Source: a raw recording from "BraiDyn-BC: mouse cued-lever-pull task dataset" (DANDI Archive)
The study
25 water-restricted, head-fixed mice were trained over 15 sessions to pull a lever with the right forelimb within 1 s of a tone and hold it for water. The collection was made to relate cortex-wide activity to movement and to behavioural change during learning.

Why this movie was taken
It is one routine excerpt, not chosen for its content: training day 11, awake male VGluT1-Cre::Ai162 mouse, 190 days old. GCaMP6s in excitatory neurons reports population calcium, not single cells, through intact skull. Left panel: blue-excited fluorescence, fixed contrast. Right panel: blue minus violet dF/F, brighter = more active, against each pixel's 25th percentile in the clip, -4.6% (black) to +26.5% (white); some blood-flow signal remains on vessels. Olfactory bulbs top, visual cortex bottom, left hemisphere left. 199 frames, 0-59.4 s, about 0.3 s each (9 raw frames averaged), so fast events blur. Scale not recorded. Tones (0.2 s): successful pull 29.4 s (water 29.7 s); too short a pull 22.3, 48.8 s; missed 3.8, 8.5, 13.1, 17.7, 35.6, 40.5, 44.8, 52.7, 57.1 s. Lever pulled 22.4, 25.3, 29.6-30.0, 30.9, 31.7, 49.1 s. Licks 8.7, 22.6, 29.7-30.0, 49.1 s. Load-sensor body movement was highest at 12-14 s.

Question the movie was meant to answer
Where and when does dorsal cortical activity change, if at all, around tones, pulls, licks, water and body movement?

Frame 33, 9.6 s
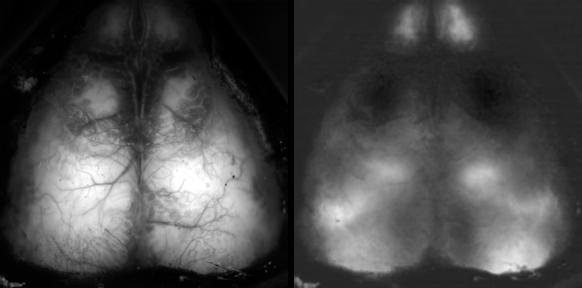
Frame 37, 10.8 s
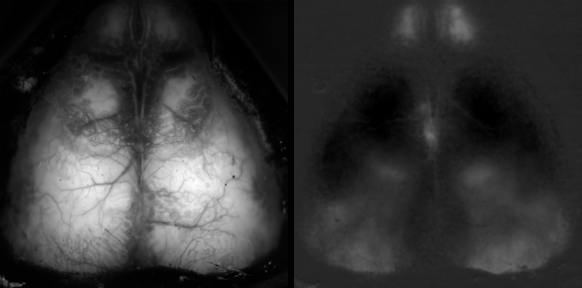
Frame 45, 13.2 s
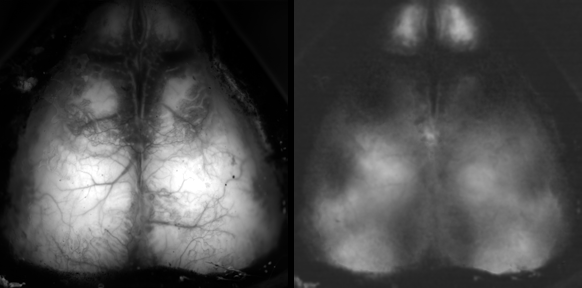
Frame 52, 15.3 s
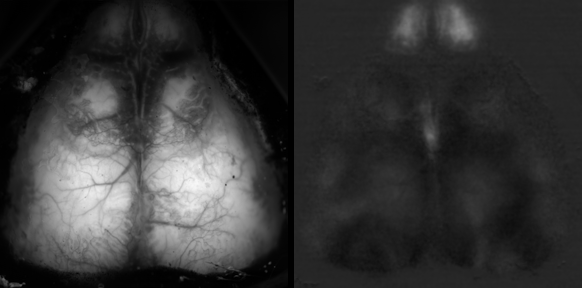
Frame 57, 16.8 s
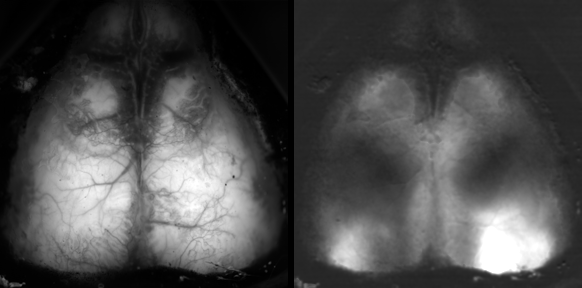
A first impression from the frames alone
The frontal shutdown after licking is early and deep when no water comes, later and shallower on the rewarded trial. Seen: after the three unrewarded lick episodes (8.7, 22.6, 49.1 s), anterolateral frontal cortex is below baseline about 1 s later (9.6-9.9, 23.7, 50.1 s), and very dark at 23.7 and 50.1-50.7 s. After the rewarded episode it is still active at 30.3 s, only falls below baseline by about 31.8 s, and is only moderately low at 32.1 s. The notes compared the size of the sensory surge, not the timing of the frontal low. Inference: the low may be a disengagement or missing-reward signal, and water or consumption may hold it off. Longer licking, a longer pull and the later 30.9 and 31.7 s pulls confound this, and there is only one rewarded trial.

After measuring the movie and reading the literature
Frontal dip after licking: water's role unresolved
In one clip of one mouse, frontal cortex fell below its reference level after all four lick episodes, later and less deeply on the single watered one; seven watered bouts in four mice lean the same way, but they were also longer bouts, and the lean is no longer detectable once bout length is allowed for.

What cannot be run comes first: duration- and pull-matched rewarded and unrewarded bouts from whole sessions, with jaw tracking. Without them the cause stays untested.

What is seen: in 4 of 4 lick episodes of this clip the anterolateral frontal cortex falls below its reference level, deeper than in time-shifted controls and also in blue light alone. The watered episode is later (+1.5 s from last lick, against +0.7 to +0.9 s) and shallower (-2.3%, against -3.9 to -4.5%) than all three unwatered ones. The first reader's timing needs correcting: after the 8.7 s lick the deep low comes at 10.8 s, following a rebound, and the 49.1 s fall began before the lick. The darkest frames are clipped at the display floor.

Such lows are not special to licking or to missing water. Nine of 13 lick-free frontal peaks in the clip also end below zero, one at -3.9% with no recorded lick or pull. In the five other movies 33 of 45 lick episodes dip below zero, but only two movies exceed chance, and the same mouse at rest does not.

Does water matter? Seven rewarded bouts among 33 episodes in four mice lean the reader's way: shallower by rank (p=0.028) and 0.62 s later to cross zero (p=0.016). Without this movie the delay persists (p=0.035) and the depth rank weakens (p=0.077). But mean depth does not differ (p=0.25), half-fall time shows no delay, and blue-only onset gives p=0.11. Rewarded bouts are also among the longest, and after duration adjustment no fit is significant; the four unrewarded bouts of 0.9 s or more are equally late. Against my own reading, duration does not clearly predict depth among unrewarded bouts (rho 0.19, p=0.35), and one movement-aligned, duration-matched test still favours reward (+1.18 s, p=0.018). The data cannot separate water from bout length.

My best explanation (about 65%, inferred) is that frontal activity lasts as long as the lick, pull and mouth-movement bout and then returns to or below reference. A consumption effect (about 20%) remains open; a missing-reward signal (about 5%) has least support. Averaging to 0.3 s, a single rewarded trial per excerpt and a clip-based baseline could shape the contrast, though not the lows.

The source paper captions pull-aligned traces and maps but, in passages read, no split by reward. The nearest paper opened argues that frontal reward activity in rats is driven by consummatory licking. What would be new, a reward-linked difference in a post-lick low, is unproven.

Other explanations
1. Water or its consumption holds the low off or softens it (about 20%). For: 7 of 7 rewarded bouts are in the shallower part or middle of their movie; depth rank 0.69 against 0.45, p=0.028 (5 s window p=0.008; without this movie p=0.077 and 0.021). Zero-crossing +0.62 s, p=0.016; without this movie +0.61 s, p=0.035. Aligned to last movement at matched duration +1.18 s, p=0.018. Against: mean depth 0.16 SD, p=0.25; half-fall time -0.16 s, p=0.69; blue-only onset +0.37 s, p=0.11; with a 5 s window the adjusted delay is -0.10±0.49 s.
2. A missing-reward or disengagement signal (about 5%). For: the two deepest lows follow failed pulls. Against: same-size low at 54.6 s after a missed tone with no recorded lick or pull; the 8.7 s lick had no pull, so no water was earned.
3. Blood flow or the violet correction (about 3%): same lows in blue alone; residual blood flow not excluded.
4. Baseline and display as main cause (about 7%): 25th-percentile zero and black floor define 'below baseline' and 'very dark'; the onset effect appears with a zero threshold and not with half-fall. Below zero is not shown to be inhibition.

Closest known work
Nearest: PMC3622888 (opened, passages): rat medial prefrontal neurons, reward-related activity argued to be driven by consummatory licking. Same: outcome differences tied to consumption. Differs: species, area, method, no post-lick low in passages read.
PMC12307678 (opened, passages): same data; pull-aligned activity; no reward split found.
PMC8285666 (opened, passages): mouse wide-field deactivation of orofacial sensorimotor cortex; follows a whisker cue before licking, not an outcome.
PMC11753378 (opened, passages): neurons in mouse M1, M2 and other dorsal areas activated by lack of expected reward, reported as distinct from movement end and licking; not a population low.
PMC8856656 (opened, passages): reward responses by cell type in mouse M1.
PMC13346651, PMC8186564: abstracts only.
Left as new: only an unproven reward-linked difference in a post-lick frontal low.

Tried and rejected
- My first draft said depth did not differ with reward. That held for means (p=0.25) but not for ranks (p=0.028); withdrawn.
- Blue-only depth rank: 0.66 against 0.46, p=0.051; without this movie p=0.136.
- Duration-adjusted models, corrected or blue, 3 or 5 s, zero or half-fall, with or without this movie: 0 of 16 onset fits and 0 of 8 depth fits reach p<0.05. Few events, so this is weak evidence of absence.
- Threshold -1% instead of 0: delay 0.45 s, p=0.046; duration-matched p=0.099.
- Last-movement alignment: 0.62 s, p=0.06 pooled.
- Finer frontal ROIs: the rewarded low is the shallowest in all three (-2.3 to -3.2%).
- Lick peaks against lick-free peaks, five task movies: 30 of 39 against 9 of 17 followed by a below-zero low, depth p=0.037: licks add something beyond spontaneous swings, but the lick-free peaks come from only three movies.
- Many tests, no multiple-testing correction.
- Data handling: 9-frame averaging gives 0.3 s steps, so the 0.6-0.8 s onset difference is 2-3 samples; the 60 s excerpt supplies one rewarded trial; clip baseline and floor set the zero and cap depth. These could exaggerate or blur the contrast but did not create the lows, which are in blue alone.

